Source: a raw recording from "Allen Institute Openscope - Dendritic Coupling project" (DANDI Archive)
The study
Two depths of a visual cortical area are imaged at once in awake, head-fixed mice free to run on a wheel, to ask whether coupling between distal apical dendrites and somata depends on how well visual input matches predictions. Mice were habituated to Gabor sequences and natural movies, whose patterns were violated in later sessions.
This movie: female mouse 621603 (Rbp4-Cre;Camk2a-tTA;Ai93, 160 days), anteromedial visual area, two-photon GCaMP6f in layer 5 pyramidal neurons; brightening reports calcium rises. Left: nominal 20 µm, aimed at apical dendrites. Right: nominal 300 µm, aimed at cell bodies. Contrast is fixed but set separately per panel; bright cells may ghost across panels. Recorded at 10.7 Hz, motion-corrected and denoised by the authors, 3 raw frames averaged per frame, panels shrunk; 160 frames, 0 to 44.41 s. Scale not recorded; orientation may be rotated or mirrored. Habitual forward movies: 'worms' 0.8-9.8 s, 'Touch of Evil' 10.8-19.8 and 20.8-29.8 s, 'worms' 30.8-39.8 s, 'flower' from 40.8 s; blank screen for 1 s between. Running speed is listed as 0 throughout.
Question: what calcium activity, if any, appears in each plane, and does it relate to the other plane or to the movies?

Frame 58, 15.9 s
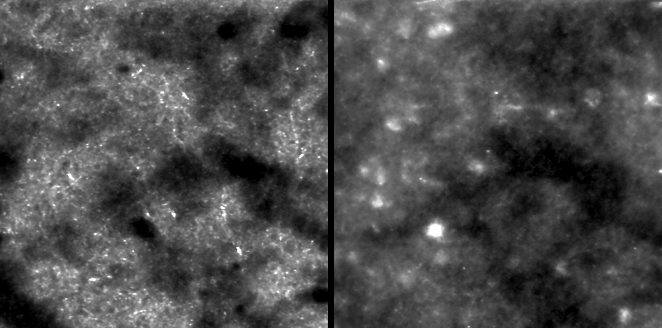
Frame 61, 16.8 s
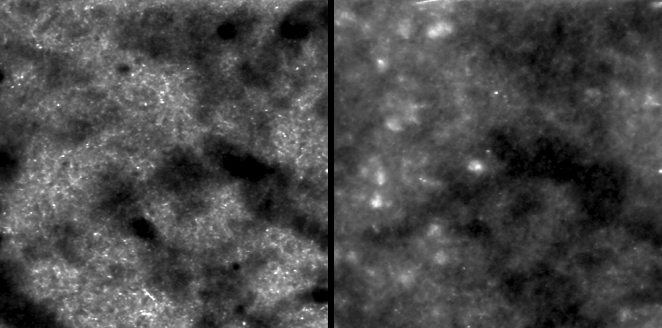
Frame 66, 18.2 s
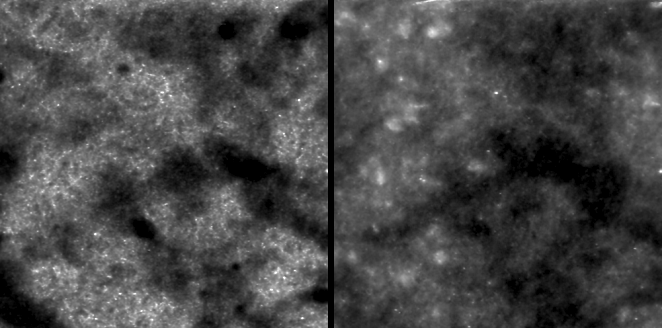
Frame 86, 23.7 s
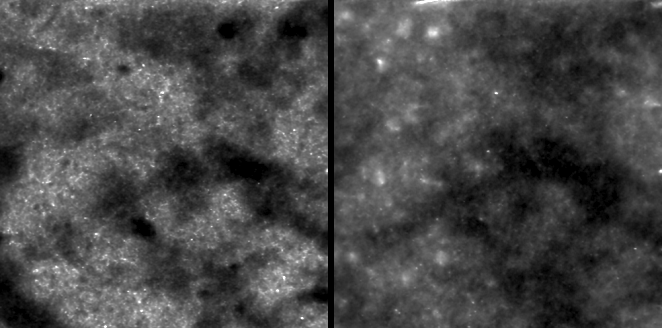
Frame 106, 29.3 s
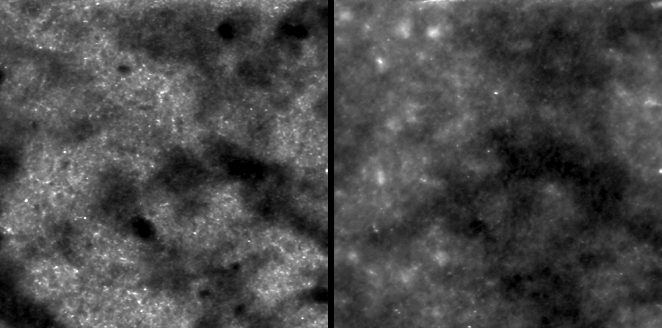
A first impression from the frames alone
A converging branch pair recurs with one soma; branches fade before it and may rise before it. Seen: the pair lit with this soma at 33.8 and 43.3-43.6 s, and one member also lit at 15.9 s. At 43.3 s the branches were near peak while the soma was at little more than a third of its own; they also decayed faster. Known: thin processes tend to have faster calcium kinetics, so an earlier peak alone does not prove dendritic initiation. Inference: tuft-initiated event, faster branch kinetics, or scan-timing difference between planes.

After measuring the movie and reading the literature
Two dendrite branches light up with one cell
Short branches near the brain surface flashed whenever one deeper cell body did (3 of 3 times in this movie) and faded sooner, but they rose clearly earlier only once, which fits the known faster calcium signals of dendrites better than proof that the branches started the events.

The test that would decide onset order could not be run: it needs raw, unaveraged 10.7 Hz traces without denoising, and a reconstructed cell. What follows is therefore about co-activity and shape, not initiation.

A layer 5 pyramidal cell sends an apical dendrite to the surface, where it branches into a tuft. Here one deep soma and two thin surface processes light up together. The diagonal branch joined the soma in 3 of 3 events and the horizontal branch clearly in 2 of 3. The event at 15.9 s, listed as one branch lighting, also had a weak soma. Masks chosen from one late event recover both branches in the other and find no event elsewhere. The soma is the best match of 65 deep regions, and position and shape exclude bleed-through.

The branches faded faster in 3 of 3 events, slightly in the first, but rose clearly earlier in only 1 of 3: at frame 156 they stood at 0.77 of peak against 0.28 for the soma. That gap is unusual; 1 of 61 surveyed events reached it.

In this mouse's session 13 days later, the field registers to this one. The mapped soma again had a partner branch, 12 px from the expected place, and 1 of 33 somata, this one, had such a partner. The exact masks failed and the choice was post hoc, so identity is probable. There the branch led in 2 of 3 joint events, did not lead in one, once peaked weakly without the soma, and missed one somatic event. These counts keep a tuft-led event possible and raised its probability.

The ordinary account still fits better. In 61 events of 40 automatic pairs in five movies, branches were centred earlier in 53 events and 33 pairs, by about 0.1 s. Some pairs may be wrong and events are not independent. Layer 5 neurons in V1 are reported to have highly correlated tuft and soma transients with slower somatic rise and decay. Longer somatic activity could exaggerate the lead; this is inferred, because two-impulse fits improve every trace.

Averaging three raw frames (0.28 s), the authors' denoising and clipping could each distort timing. Clipping was checked and does not remove the lead; averaging and denoising could affect it and were not testable. Slight focus change may hide the horizontal branch at 15.9 s. The excerpt is 44 s, so three events are all there is. They fell in three different movie presentations, so no link to the movies is claimed.

Nearest paper opened: PMC6974354. What remains new is another area, another indicator and one probable cell, so the finding is real but ordinary.

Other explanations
Tuft-initiated events (about 12%). For: lead in 1 of 3 events here; in the probable same cell 13 days later (rec_15983804), branch (207, 114) led in 2 of 3 joint events: frame 59, 0.77 vs soma 0.37 of peak; frame 87, branch peak one frame before a weak soma rise. A small branch peak (6.1 SD, frame 28) had a silent soma (1.0 SD). Against: no lead at frames 58 and 122 here or 43 there (branch 0.34, soma 0.42); one soma event there (13 SD, frame 16) lacked any branch event above 6 SD; free-lag fits have the wrong sign (-0.09, -0.03 s), though weakly constrained.
Different, co-active cells (about 8%): n is 3 and 10 of 65 deep ROIs were active at frame 58; the second session argues against.
Scan-timing offset (about 2%): a fixed offset cannot give a lead in only 1 of 3. Deep cells imprint 7.3% at the same place in the left plane (shuffled-place null 0.9%, SD 1.2%, maximum 4.8%), as simultaneous planes would.
Artefact of denoising, averaging or drift making the lead (about 3%): cannot be excluded from these data.
Crosstalk creating the pair: rejected by position and shape.

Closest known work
PMC6974354 (opened), nearest. Same: layer 5, awake visual cortex, highly correlated tuft, trunk and soma transients; somatic rise and decay slower than dendritic; 1.4% of tuft events without soma, about 40% of somatic events lost before the tuft, 3% branch-specific. Differs: V1, GCaMP6s, semi-simultaneous planes 170 um apart, reconstructed cells; here AM, GCaMP6f, nominal 20 and 300 um, no reconstruction. Left as new: only another area, indicator and a single probable cell; no new principle.
PMC10192216 (opened): OpenScope somata and dendrites; passages seen give no paired onset timing.
PMC10860604 (abstract only): pattern-violation responses of somata and dendrites.
PMC9795003 (abstract only): calcium develops faster in dendrites of cultured hippocampal neurons.

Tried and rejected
Exact branch masks carried to rec_15983804 did not follow the mapped soma (r -0.49 and -0.11), and local superficial registration was modest (0.47; deep 0.71). A branch 12 px away did (r 0.82, null at most 0.48, next deep partner 0.31), and only 1 of 33 somata, the mapped one, had a partner within 13 px of the mapped diagonal; the match was sought after the masks failed, so it is probable only.
Ghost template of the diagonal branch: inconclusive, ranks 28, 10 and 2 of 441.
First survey with clipped, duplicated events, replaced by checks.
Kinetic fits: hit bounds; no onset order claimed.
Other left-panel spots following the soma, (260, 38), (305, 149), (281, 237): not assigned. Spot (305, 149) peaked one frame before the soma at event 122 (1.00 at frame 121, soma 0.36), which favours a lead if it belongs to this cell; (174, 66) and (48, 150) peaked one frame early at event 157 only.

